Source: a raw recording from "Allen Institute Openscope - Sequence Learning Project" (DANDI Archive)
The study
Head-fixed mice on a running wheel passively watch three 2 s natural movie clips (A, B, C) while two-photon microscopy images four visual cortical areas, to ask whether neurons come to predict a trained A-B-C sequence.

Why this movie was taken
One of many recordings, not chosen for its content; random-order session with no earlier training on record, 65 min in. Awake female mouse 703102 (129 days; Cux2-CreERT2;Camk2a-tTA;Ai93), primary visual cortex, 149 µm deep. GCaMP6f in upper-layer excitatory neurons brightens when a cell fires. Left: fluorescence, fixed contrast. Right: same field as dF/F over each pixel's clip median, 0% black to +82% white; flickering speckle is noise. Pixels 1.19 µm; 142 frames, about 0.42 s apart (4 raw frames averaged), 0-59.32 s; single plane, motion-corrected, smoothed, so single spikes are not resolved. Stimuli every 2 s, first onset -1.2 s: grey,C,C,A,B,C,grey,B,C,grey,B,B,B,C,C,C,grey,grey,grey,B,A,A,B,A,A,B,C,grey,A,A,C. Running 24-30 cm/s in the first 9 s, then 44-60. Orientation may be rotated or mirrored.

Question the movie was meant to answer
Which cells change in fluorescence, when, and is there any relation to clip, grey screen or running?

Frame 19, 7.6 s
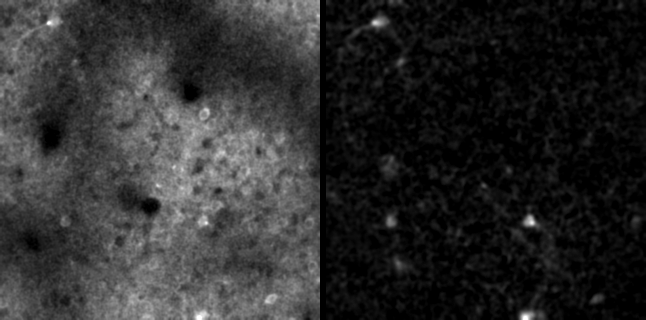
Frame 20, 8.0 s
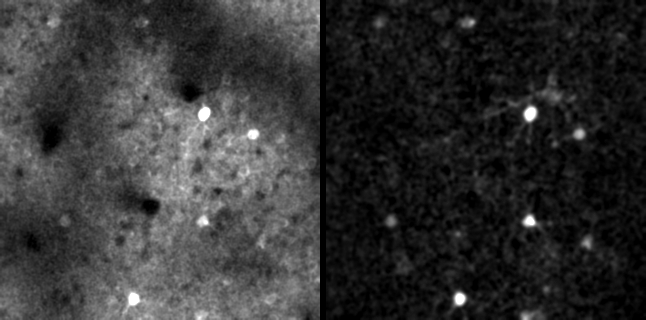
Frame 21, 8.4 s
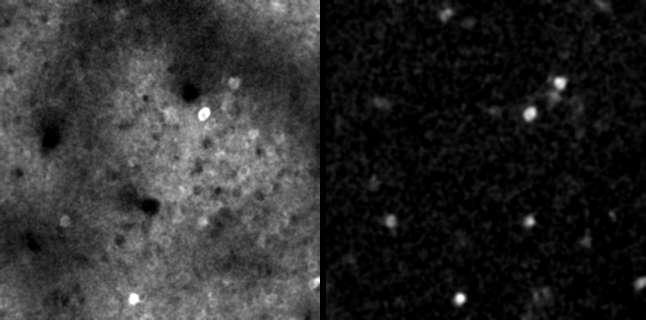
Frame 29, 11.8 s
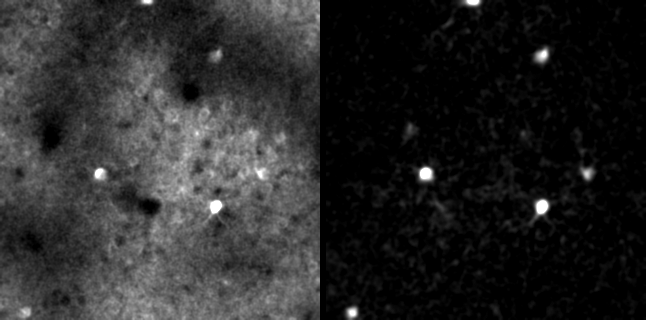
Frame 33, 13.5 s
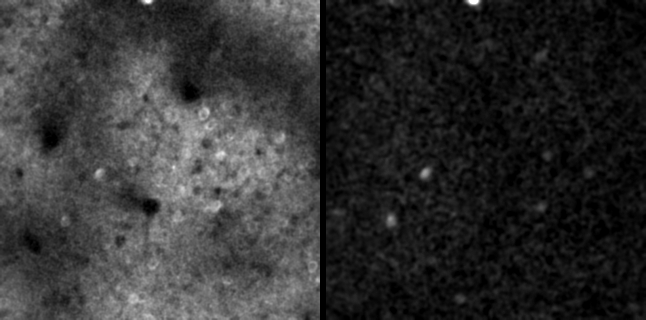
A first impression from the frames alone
Clips A and B may recruit different neurons before and after the change in running speed. Seen: in the only slow-running A and B (about 5.0 and 8.0 s) the same perivascular soma is strongly active in both clips; the positions match in the close-ups, a link the notes did not make. It saturates at 8.0 s with processes lit. In that first B the later reliable mid-B soma is only weak, and in that first A the compact and edge early-A cells are silent. From the second B on (13.9 s), at about twice the speed, the mid-B soma dominates and the perivascular soma does not dominate any later B. The late-C cell fires in both states. Known: locomotion changes V1 gain, with different signs in different cells. Inference: state may swap ensemble members with no rise in total activity, so asking only whether the population brightens with speed would miss it. Limits: one slow trial per clip, speed confounded with elapsed time, the perivascular cell fires again at 51.7-52.2 s at high speed, and the compact cell is weak at 45.0 s at high speed.

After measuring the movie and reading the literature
First A is odd; running not shown responsible
In one slow-running stretch a mouse visual-cortex cell fired strongly in the first showings of clips A and B while the usual cells were weak or silent, but with one slow trial of each clip, no such change in clip C, and similar single-cell lapses at fast running, a running-driven change of cells is not shown, and the odd first A is unexplained.

The cause could not be tested: the full session, gaze and pupil were not available, and this minute holds one slow A of seven and one slow B of eight.

What is seen is sound. One upper-layer cell beside a vessel fires strongly in the first A and first B, and it is distinct from its neighbour. The usual mid-B cell is at its weakest there (0.40; later 0.53-1.19), and two early-A cells are nearly silent (0.08, 0.11). Stable position, focus and brightness exclude movement. Four-frame averaging and smoothing blur spike timing and saturation caps the bright cell, but neither can silence other cells in one trial. Excerpting one minute could produce the apparent pattern, because it leaves one slow trial per clip.

The general claim of a speed-driven swap is weak. Clip C, with two slow trials of eight, shows none (difference -0.04). B1 misses 0 of 3 reliable B cells, and the last fast B is nearly as far from the middle six (0.64) as B1 (0.60); the B difference includes zero when cells are resampled. Another B cell fires equally in slow B1 and fast B2. In the same field five days later, with fast running and fixed order, mid-B still varies 0.34-0.90 and compact A nearly vanishes in 2 of 10 trials.

Clip A does not fit so easily. A1 misses 7 of 8 reliable cells, and its difference (0.28) stays above zero when cells are resampled and without the bright cell. The worst of ten training A trials misses 5 of 10, and the edge cell never fails there. Ordinary variability seen in that control therefore does not reach A1, and drift is not supported for A. In the LM movie the slowest C is also an outlier, though the slowest B is not. These speak for a state effect. But A1 is also the only A after C, and mid-B strength sorts by preceding stimulus (post hoc p 0.009), which training only partly supports. Speed, predecessor, gaze and time cannot be separated.

The nearest opened work reports that running and pupil change the similarity of movie responses, that V1 cells have mixed speed tuning, and that movie episodes vary in gain. No paper on this dandiset was found. I infer ordinary variability plus one unusual early stretch (about 55%); speed-driven exchange is about 15%.

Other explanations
R1. Running speed changes ensemble members: about 15%. For: A1 and B1 are both slow and each its clip's worst trial; LM slow C outlier; speed slope -0.028, p 0.075, after time. Against: C unchanged in 2 slow trials, B1 misses 0 of 3 reliable cells, perivascular cell fires in a fast C, edge and compact cells also fail in a fast A.
R2. Preceding stimulus: about 15%. For: mid-B sorts by predecessor: after A 0.40, 0.77, 0.53; grey 0.94, 0.95, 0.97; B 1.18, 1.19 (post hoc permutation p 0.009; residual calcium inflates B-after-B). A1 is the only A after C. Against: in training A always follows C, yet edge A fires in 10 of 10; mid-B after A reaches 0.90 (another day).
R3. Gaze, pupil or arousal event at 5-8 s: about 13%, untested; it could produce A1 and the shared cells without running as cause.
R4. Movement, focus, saturation or neighbour confusion: below 2%.

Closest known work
Nearest, opened by passages: PMC9481246: similarity of population responses to repeats of a movie falls as running or pupil changes, and independent behavioural modulation is tested against gain. Same: question and measure. Differs: Neuropixels, 30 s movies, many repeats.
PMC8967903 (opened by passages): Allen two-photon data; V1 cells with positive, negative and non-monotonic running-speed tuning, also with natural stimuli. Differs: pooled cells, not clip ensembles.
PMC8397750 (opened by passages): sparse V1 movie episodes, stable in time and unstable in gain, high trial variability. Differs: weeks.
PMC11888233 (opened by passages): V1 modules with different locomotion modulation; rest versus running.
PMC8397766 (abstract only): V1 movie drift across sessions.
Left as new: at most a stimulus-specific exchange (A, not C) between two running speeds, which one trial does not establish.

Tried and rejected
Neighbour confusion and motion: rejected. Swap in clip C: absent. Full account by preceding clip: not upheld in training. 'Ordinary variability explains everything': dropped after checks, since no training A trial reaches A1's distance. Perivascular cell in training: dim (largest peak 0.13), so not testable. More events at A1-B1 (32 in 4 s): matched at 40.8-44.8 s, fast. A check failed on a software argument; its registration was replaced in a check.

